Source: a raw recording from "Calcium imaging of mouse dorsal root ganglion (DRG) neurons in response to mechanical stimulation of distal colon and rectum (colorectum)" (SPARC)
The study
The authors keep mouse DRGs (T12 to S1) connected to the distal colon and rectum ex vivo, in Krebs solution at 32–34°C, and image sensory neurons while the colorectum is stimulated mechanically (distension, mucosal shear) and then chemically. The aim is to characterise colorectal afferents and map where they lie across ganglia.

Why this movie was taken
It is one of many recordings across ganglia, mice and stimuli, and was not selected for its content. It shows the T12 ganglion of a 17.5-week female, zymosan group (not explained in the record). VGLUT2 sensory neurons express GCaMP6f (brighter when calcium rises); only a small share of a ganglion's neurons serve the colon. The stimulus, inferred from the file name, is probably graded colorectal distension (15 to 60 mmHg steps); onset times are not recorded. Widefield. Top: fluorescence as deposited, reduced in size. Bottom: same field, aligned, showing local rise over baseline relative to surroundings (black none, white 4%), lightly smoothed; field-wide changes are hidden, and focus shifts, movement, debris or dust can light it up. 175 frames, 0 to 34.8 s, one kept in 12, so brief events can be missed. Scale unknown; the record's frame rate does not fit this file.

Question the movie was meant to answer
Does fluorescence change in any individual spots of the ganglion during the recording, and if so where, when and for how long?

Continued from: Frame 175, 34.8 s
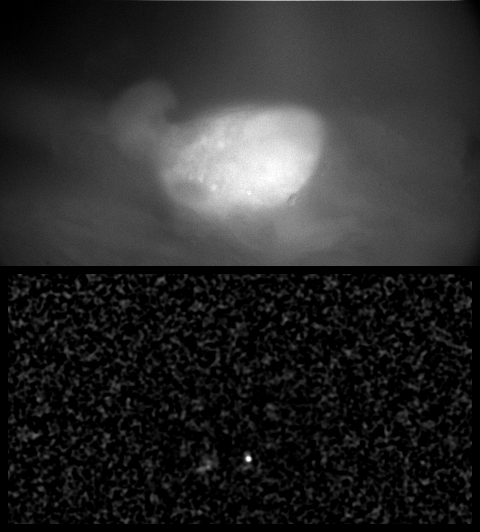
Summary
Colorectal afferents convert gut-wall stretch into spikes. When spikes invade the soma in the ganglion, calcium enters and GCaMP6f brightens, then dims as pumps and buffers clear it. Most of this T12 ganglion stayed near rest while a few cells were active at staggered times. One neuron among the lobed-end somata began with high calcium, started falling at about 4.4 s, and reached baseline by about 8–9 s; it rose again weakly at about 23.2–24, 27 and 28.6–31 s. A separate cell near the lobed-end margin fired intermittently, most clearly at 1.4, 3.2–4.4, 5.4–6.4 and 14.8–17.4 s. Weaker rises came from a cell toward the opposite end at the start and again at about 10–11.4 s, a nearby soft-edged cell at about 14.6–18.5 s, a cell just inside one long margin from about 17.6 to 20.8 s, and a deep cell briefly at 12.2, 23.2 and 27 s. A second strong neuron, near the other long margin, appeared at about 19.8 s and reached the display ceiling by 21.0 s. Its calcium partly fell and rebounded from about 26.2, 30.6 and 31.6 s, probably as firing waxed and waned, and was still high at 34.8 s.

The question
Yes, fluorescence changes in individual spots, and where and when can be read for most of them. Two are strong: the lobed-end neuron (about 10% above its surroundings' baseline at 0.0 s, near baseline by 8–9 s, later weak rises of 2–3%) and the long-margin neuron (absent at 19 s, 5–7% from 21 s to the end, at least 15 s). The intermittent marginal cell (up to 3%) and the soft-edged, opposite-end and long-margin cells (about 2% each) are weaker but compact, fixed in place and not explained by the tiny tissue shifts. The deep cell is probable. The broad patch near the lobed-end part of the long margin from 28 s is a different place from the intermittent cell and may be partly movement. The first cell's onset and the last cell's end fall outside the recording. No stimulus timing links any cell to the colon, and because the recorded frame rate does not fit the file, durations in seconds are less certain than their order.

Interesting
1. The strong cells and the weak cells differ in how well they repeat. In another recording of this ganglion, probably also distension, the weak long-margin cell rises again at 17–21 s and the soft-edged cell again at about 14–18 s, though it is active at other times too, while neither strong neuron responds. The weak pair may therefore be driven by the stimulus and the strong pair by something else, such as spontaneous firing. The repeat is clear, its cause a guess. Several distensions with logged pressure, plus retrograde tracing from the colon, would distinguish these.

2. The long-margin neuron repeatedly reversed its decline before recovering. Changing spike rate, perhaps driven by spontaneous gut contractions, could do this. I am fairly sure of the reversals and moderately sure of the firing explanation: neighbouring somata stayed steady, but the first rebound coincided with a slight shift of the tissue. Simultaneous recording of its axon's spikes and gut pressure, then blocking contractions, would test it.

3. The lobed-end neuron took about four seconds to return to baseline, whereas GCaMP6f in mouse DRG somata usually recovers within 1–2 s of a spike [PMC6513768]. This may reflect tapering spikes or slow clearance of a large load; pumps into the endoplasmic reticulum and out of the cell do most of the clearing in DRG neurons, and mitochondria also contribute when loads are large [PMC6709205]. I am confident of the slow fall, not its mechanism. Fixed electrical spike trains with and without inhibitors of each route would separate these.

